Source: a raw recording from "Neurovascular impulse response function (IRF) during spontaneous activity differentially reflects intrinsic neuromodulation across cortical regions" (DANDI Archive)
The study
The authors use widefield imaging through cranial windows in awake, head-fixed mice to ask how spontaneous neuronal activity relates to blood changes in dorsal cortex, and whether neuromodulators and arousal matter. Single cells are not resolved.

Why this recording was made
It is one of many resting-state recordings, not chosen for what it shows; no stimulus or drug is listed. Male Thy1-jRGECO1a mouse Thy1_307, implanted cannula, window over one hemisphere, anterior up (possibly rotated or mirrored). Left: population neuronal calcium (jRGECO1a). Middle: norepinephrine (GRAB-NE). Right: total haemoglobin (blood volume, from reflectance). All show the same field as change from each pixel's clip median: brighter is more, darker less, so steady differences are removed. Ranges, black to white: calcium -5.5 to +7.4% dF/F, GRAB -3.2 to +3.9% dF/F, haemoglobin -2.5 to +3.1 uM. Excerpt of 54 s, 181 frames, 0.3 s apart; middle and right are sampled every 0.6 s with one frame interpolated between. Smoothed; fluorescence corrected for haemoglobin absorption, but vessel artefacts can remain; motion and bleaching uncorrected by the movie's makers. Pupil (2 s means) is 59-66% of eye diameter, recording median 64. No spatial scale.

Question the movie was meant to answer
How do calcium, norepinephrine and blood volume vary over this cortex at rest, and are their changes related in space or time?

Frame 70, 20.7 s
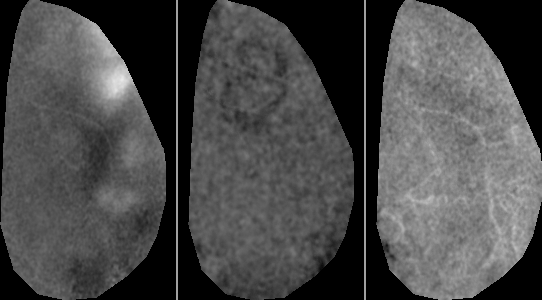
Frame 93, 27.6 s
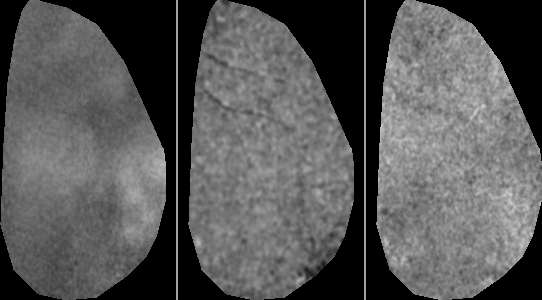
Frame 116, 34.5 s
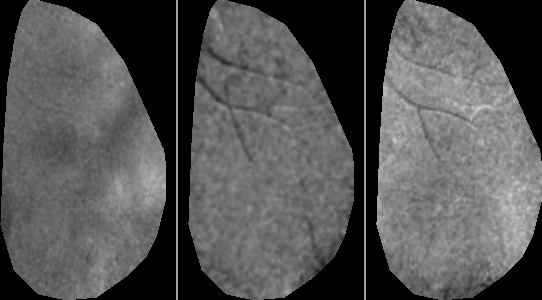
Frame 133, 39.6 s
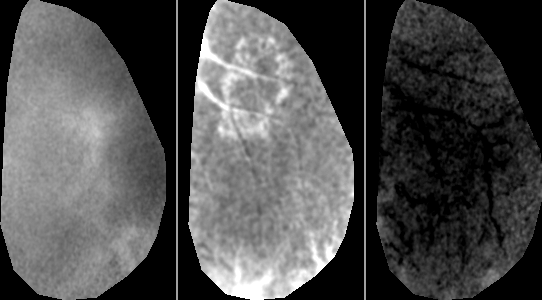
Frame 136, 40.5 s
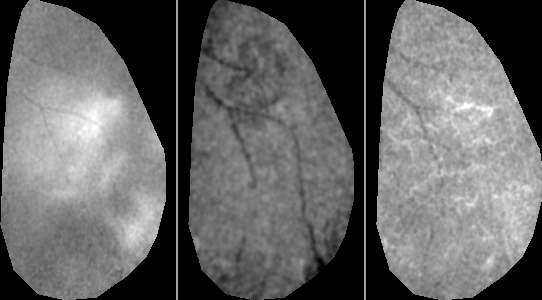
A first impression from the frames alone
Local coupling may show up mainly as sparing from a shared emptying. Seen: after the strong anterolateral focus at 20.1 to 20.7 s, anterolateral cortex keeps more blood at 21.6 s while the rest of the hemisphere is depleted. After anterior and lateral activity at 29.1 to 29.7 s, anterior tissue is less depleted at 30.6 s than the silent central and posterolateral tissue. The notes report similar sparing posterolaterally at 33.6 s and in the central-lateral branch at 42.0 s. Inference: local dilation is small next to the hemisphere-wide swing, so it is easiest to see as resistance to that swing. This would make coupling look weak if only filling peaks were counted. Far lateral cortex does not clearly follow the rule.

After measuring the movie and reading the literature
Active cortex keeps slightly more blood during emptying
When blood volume fell across one mouse's cortex, patches that had been active about a second earlier tended to lose a little less, but in 4 of 4 other recordings the same local link was at least as strong when blood volume rose, so this looks like ordinary local coupling on a larger shared swing.

What limits this comes first. The reader's stronger claim, that coupling shows mainly as resistance to emptying, failed in 0 of 4 other calcium movies' favour: none has a higher slope at troughs than at peaks. Causation cannot be tested here.

What is seen: when blood volume falls across this hemisphere, recently active cortex tends to fall less. At 21.6 s anterolateral cortex, strongly active at about 20.1 s, was 0.12 uM above its own mean while the hemisphere was 0.53 below. Of four named examples, two beat time-shifted calcium (r=0.80, 0.65) and two do not (p 0.16, 0.22). Of 20 troughs, 15 match in the right direction, 6 individually beat the null, and the deepest shows no match. Pooled, troughs give r=0.38 (p 0.014), with a lag of about 1 s. The effect is small: calcium explains a local SD of 0.12 uM beside a shared SD of 0.76, and it is weaker in the second half (slope 0.14 against 0.36).

Peaks couple too (r=0.23), and mid-phase samples as well as troughs (r=0.38). In this movie the trough slope is higher than the peak slope with the reader's lag window; a constant-slope simulation gives that in 3% of runs. But it nearly vanishes at 0.9-1.2 s. Elsewhere, slopes lean the other way, sometimes with confidence intervals clear of zero, so strict additivity is not proven either. In the same mouse's other resting recording the trough relation disappears once regional gain is removed (r=-0.07), one of the reader's own refuting outcomes. Under blockade it appears only at a later lag.

My reading, at about 75%, is ordinary lagged coupling riding on a larger shared swing. The nearest paper opened, Pisauro 2016 (PMC4922613), reports blood signals as a local plus a nearly twice larger global part; PMC10592480 reports jRGECO1a-to-haemoglobin coupling. The source abstract describes calcium plus norepinephrine regression; the full paper was not accessible.

Could processing produce it? Median subtraction cannot, because each patch's mean was removed again; interpolated frames were excluded. Subtracting the hemisphere mean makes some patches look spared by construction, but not the match with earlier calcium, which the shifted null tests. Haemoglobin is a 0.6 s snapshot series; breathing near 1-4 Hz may alias into the shared 2-3 s swing and move which samples count as troughs. That is untested. The authors' haemoglobin correction of calcium could leave crosstalk, but the near-zero lag-0 value argues against it. The 54 s excerpt is short, and the trough excess may be an excerpt effect.

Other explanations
1. Coupling specifically better expressed at troughs (reader's): about 10%. For: main movie, broad window, bootstrap CI 0.007-0.27, simulation p 0.03, low/mid/high filling slopes 0.26/0.22/0.18. Against: window-dependent, concentrated in the first half, 0 of 4 other movies.
2. Same areas spared whatever the activity (regional gain or rim): about 10% as main cause, and a real contributor. Fixed map holds 21% of trough residual variance here, 41% in rec_16137847, 53% in rec_16137872. Within-patch coupling survives here (r=0.44) but not in rec_16137847 (r=0.19, p 0.26). Likely part of the 30.6 and 39.6 s rims (maps).
3. Haemoglobin leaking into fluorescence: about 3%. Mutant-sensor fluorescence gives its largest r at zero lag (0.38) and none by 1.8 s; calcium here gives -0.07 at zero lag. The control is another fluorophore in another mouse, so this is indirect.
4. Delayed emptying of one area: adjusting for earlier local haemoglobin halves-to-thirds the slope (0.22 to 0.14) without abolishing it. Anterolateral cortex empties late (-1.66 uM at 23.4 s, hemisphere -0.66), so that 'sparing' is partly postponement.
5. Sampling: see full report; about 2% as the source of the local relation.

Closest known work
Nearest: PMC4922613 (Pisauro 2016; opened). Same: awake mouse blood-volume imaging as local plus global parts, global almost twice as large. Differs: stimulus-driven visual cortex, no calcium. Left as new: only the description of spontaneous local coupling at troughs, which follows from such a sum; no new principle.
PMC10592480 (opened, passages): Thy1-jRGECO1a mice with HbT, neural events followed by HbT in almost all regions, 1.5 s lag, linear convolution. No sparing analysis in the passages read.
PMC11177117 (opened, passages): jRGECO1a plus haemoglobin widefield system; no trough analysis in the passages read.
PMC9235295 (abstract only): blood flow follows smoothed local firing.
PMC7758068 (abstract only): large arousal-state swings.
Cardoso 2012: seen only in Pisauro's text and references, not opened.

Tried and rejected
Patch sizes 20, 26, 40 px; two lag windows; two trough thresholds; gain removal: trough coupling stays positive in the main movie, the trough-over-peak excess does not hold up. Constant-slope simulation: disagrees with strict additivity in the main movie at p 0.03. Interaction of slope with filling: mixed across movies. Dropping the 18-24.6 s cluster, split halves, filling terciles, common lag for the blockade movie, gap per unit calcium. I withdraw an earlier raw gap comparison (0.32-3.16 uM) as evidence on its own, because calcium contrast is also larger at peaks; the per-unit ratios replace it. GRAB-NE and mutant-sensor predictors. Clipping about 0.1-0.2% of pixels at each end. Could not be run: full-rate 10 Hz data, whole recordings, motion registration, other high-pupil movies.

